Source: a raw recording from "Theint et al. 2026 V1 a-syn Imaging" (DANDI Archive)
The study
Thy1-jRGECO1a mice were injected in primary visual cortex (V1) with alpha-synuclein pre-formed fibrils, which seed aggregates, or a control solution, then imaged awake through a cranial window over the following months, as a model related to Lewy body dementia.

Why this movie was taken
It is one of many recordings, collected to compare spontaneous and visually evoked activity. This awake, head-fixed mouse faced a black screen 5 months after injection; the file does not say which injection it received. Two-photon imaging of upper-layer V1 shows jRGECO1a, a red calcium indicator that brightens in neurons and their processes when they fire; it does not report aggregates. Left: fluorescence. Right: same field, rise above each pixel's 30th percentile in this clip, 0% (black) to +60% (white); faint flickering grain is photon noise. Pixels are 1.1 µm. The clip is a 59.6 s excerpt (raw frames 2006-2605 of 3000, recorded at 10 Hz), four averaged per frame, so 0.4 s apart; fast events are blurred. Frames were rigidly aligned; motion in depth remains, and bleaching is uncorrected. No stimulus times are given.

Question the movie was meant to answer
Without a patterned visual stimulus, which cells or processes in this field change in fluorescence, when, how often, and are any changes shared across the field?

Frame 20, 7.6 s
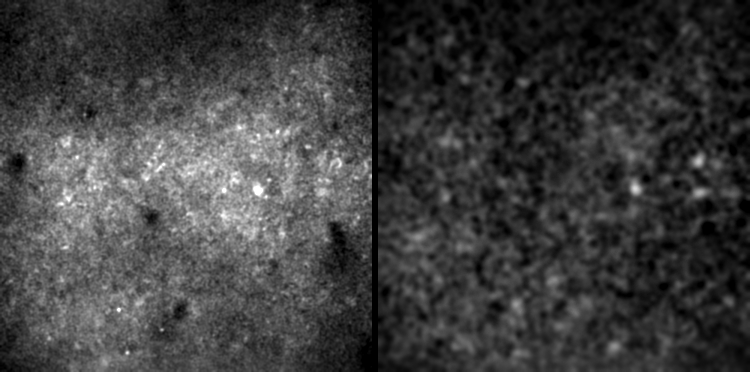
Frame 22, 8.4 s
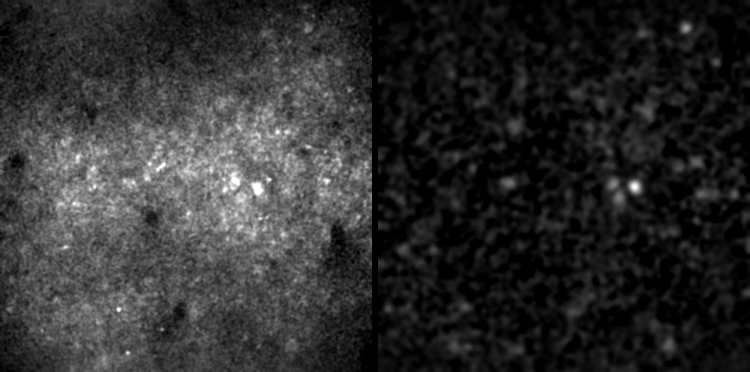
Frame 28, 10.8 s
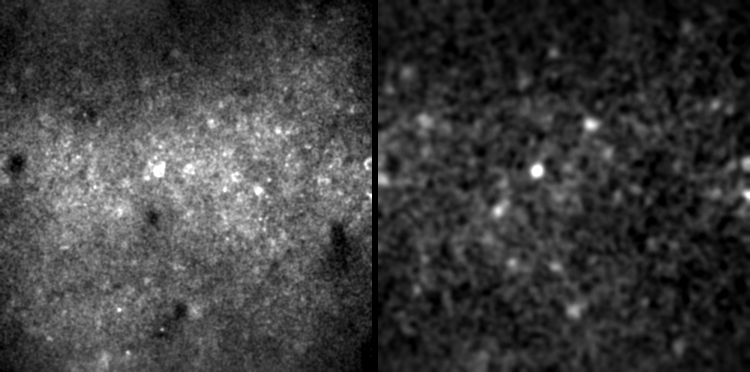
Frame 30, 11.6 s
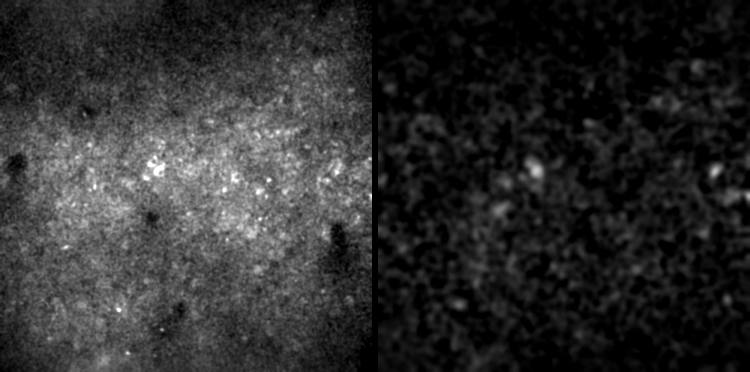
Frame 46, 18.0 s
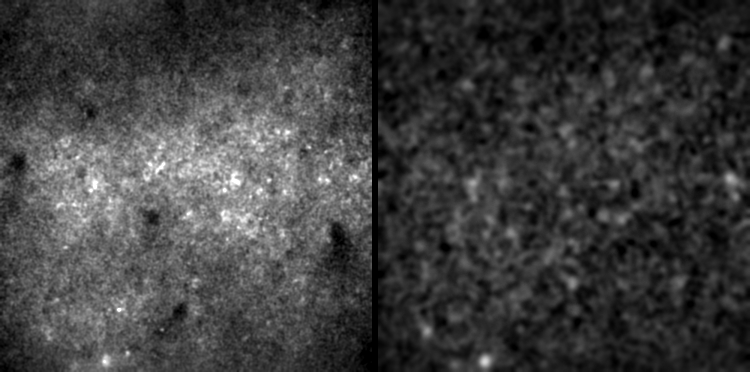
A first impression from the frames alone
The same small constellation recurs, and its main cell tends to peak as a shared rise is ending. Seen: one compact site is active at 7.6-8.4, 23.6, 35.6-37.2 and 44.0 s, and more weakly, at or next to the same place, at 32.0 and 50.8 s. At 8.4, 23.6, 35.6 and 44.0 s weaker partners lie in much the same places, on the left and sometimes lower left. The main cell is strongest after the neuropil has dropped (8.4 after 7.6; 36.0 after 35.6), and 23.6, 32.0 and 50.8 s also trail a rise. Known: this sensor clears within about one 0.4 s frame, so a late peak implies late firing. Inference: a local ensemble with a fixed lag, driven by recurrent excitation or released from inhibition after the volley. The notes treat these as separate bursts.

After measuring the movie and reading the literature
Neighbouring neurons join loosely, in no fixed order
In one minute of recording from a mouse's visual cortex, one neuron's stronger bursts usually peaked just after a field-wide rise and often included nearby neurons, but different neighbours joined each time and the order changed.

Two tests count against the finding as written. The group does not recur with the same members or order, and the lag is not significant once two volleys are left out (p=0.19 or 0.33). The decisive test, the full 3000 frames at 10 Hz, cannot be run here.

The main cell is real: 42% above its surroundings at 8.0 s, 28% at 23.6 s, 55% at 36.0 s, 25% at 44.0 s, without lateral movement above 0.2 px and with a steady bright spot beside it. It has seven strong events in this minute; the reader left out three (14.0, 18.8 and 20.8 s).

Its neighbours look like separate cell bodies. The upper-left and left cells join at 8.4 s, the upper-left alone at 23.6 s, the upper-left and lower-left at 35.6 s, the left at 43.6 s, and all three at 18.8 s. In the five events with neighbours, partners peak after the main cell in two, with it in one and before it in two. When strong, the upper-left and left cells do join it more than chance (4 of 4 and 3 of 3 events; 0 of 134 shifts), but this fades at lower thresholds (p=0.075-0.61), rests on few events and on sites picked after the fact. The lower-left is at chance. Across the field, co-activation is about 1.3 times chance at every distance, and 46 of 95 sites have more significant partners than this one.

The late peak is visible: it follows the field's highest value in 6 of 7 events. Its start is in the same frame in three, later in three and earlier in one. Only 3 of 18 field rises are followed by a strong response. The sensor in these mice is fast (half-decay 110-180 ms, PMC6181368), so long responses probably mean prolonged firing. The cell ranks 5 or 2 of 95 for late bias, so a weak preference remains possible. In 5 of 5 other movies coupling is strongest at zero lag, with no consistent excess of late cells.

Processing: four-frame averaging makes a one-frame order uncertain by a few tenths of a second; a 20% excerpt of the recording could by chance show a few late events; smoothing (2.8 px) is too small to merge cells 20 px apart.

Best reading: loose coupling to shared activity, perhaps with a weak local pairing. Cause is untested. Co-active groups in V1 are known (PMC8376248). The source preprint could not be opened.

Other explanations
1) Ensemble with fixed lag, from recurrent excitation or release from inhibition. For: 6 of 7 late peaks. Against: partner order reverses; lag not significant without two volleys; 3 of 18 field peaks followed. About 7%.
2) A specific local pairing (main with upper-left or left) beyond common drive, without fixed order. For: 4 of 4 and 3 of 3 strong partner events, 0 of 134 shifts; left partial r 0.35 with one background. Against: sites chosen after seeing events, few events, p=0.075-0.61 at 10% and 8%, r=0.17, p=0.06 with the other background. About 40%; it can hold within the best explanation.
3) Late peak from indicator decay only. Against: Thy1-jRGECO1a half-decay 110-180 ms by line (PMC6181368), so the reader was about right on the sensor. About 7%.
4) One neuron's parts. Against: separate ring-like bodies 22-33 µm apart (by eye), with lone events. About 3%.
5) Depth motion or display. Against: a check. About 3%.

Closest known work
Nearest opened: PMC8376248 (passages): spontaneous co-active ensembles in awake mouse V1 layer 2/3, tested against circular shifts. Same: area, spontaneous state, kind of null. Differs: GCaMP, 5 min sessions over weeks, many cells. Left as new: only an unproven tendency of one cell to peak after shared rises (6 of 7 events).
PMC8643497 (opened, passages): fibril-seeded mice, somatosensory cortex; pairwise correlation unchanged at rest, raised during whisking. Injection group here is unknown.
PMC6181368 (opened, passages): sensor half-decay 110-180 ms in Thy1 lines.
PMC13171287 (not opened, abstract): graded coupling of single neurons to the local population in macaque V1/V4.
PMC3689151 (not opened, abstract): repeating fixed spike sequences in hippocampal slices; fixed order is missing here.

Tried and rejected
Corrected after rechecking: my frame-level count for the left cell (7 of 8 frames, 0 of 134 shifts) becomes 4 of 5 events, p=0.12, at the same threshold; my claim that the main cell starts with the field holds for 3 of 7 events, not in general. Left-panel traces clip. The ring background contains partners and biases near pairs down (a check near-pair r negative), so a background without them was added. First ROI threshold gave 4 and 2 sites in 16236121 and 16236186, lowered to give 71 and 123. Positive control: the lag method finds zero-lag coupling in 42 of 95 main-movie sites.

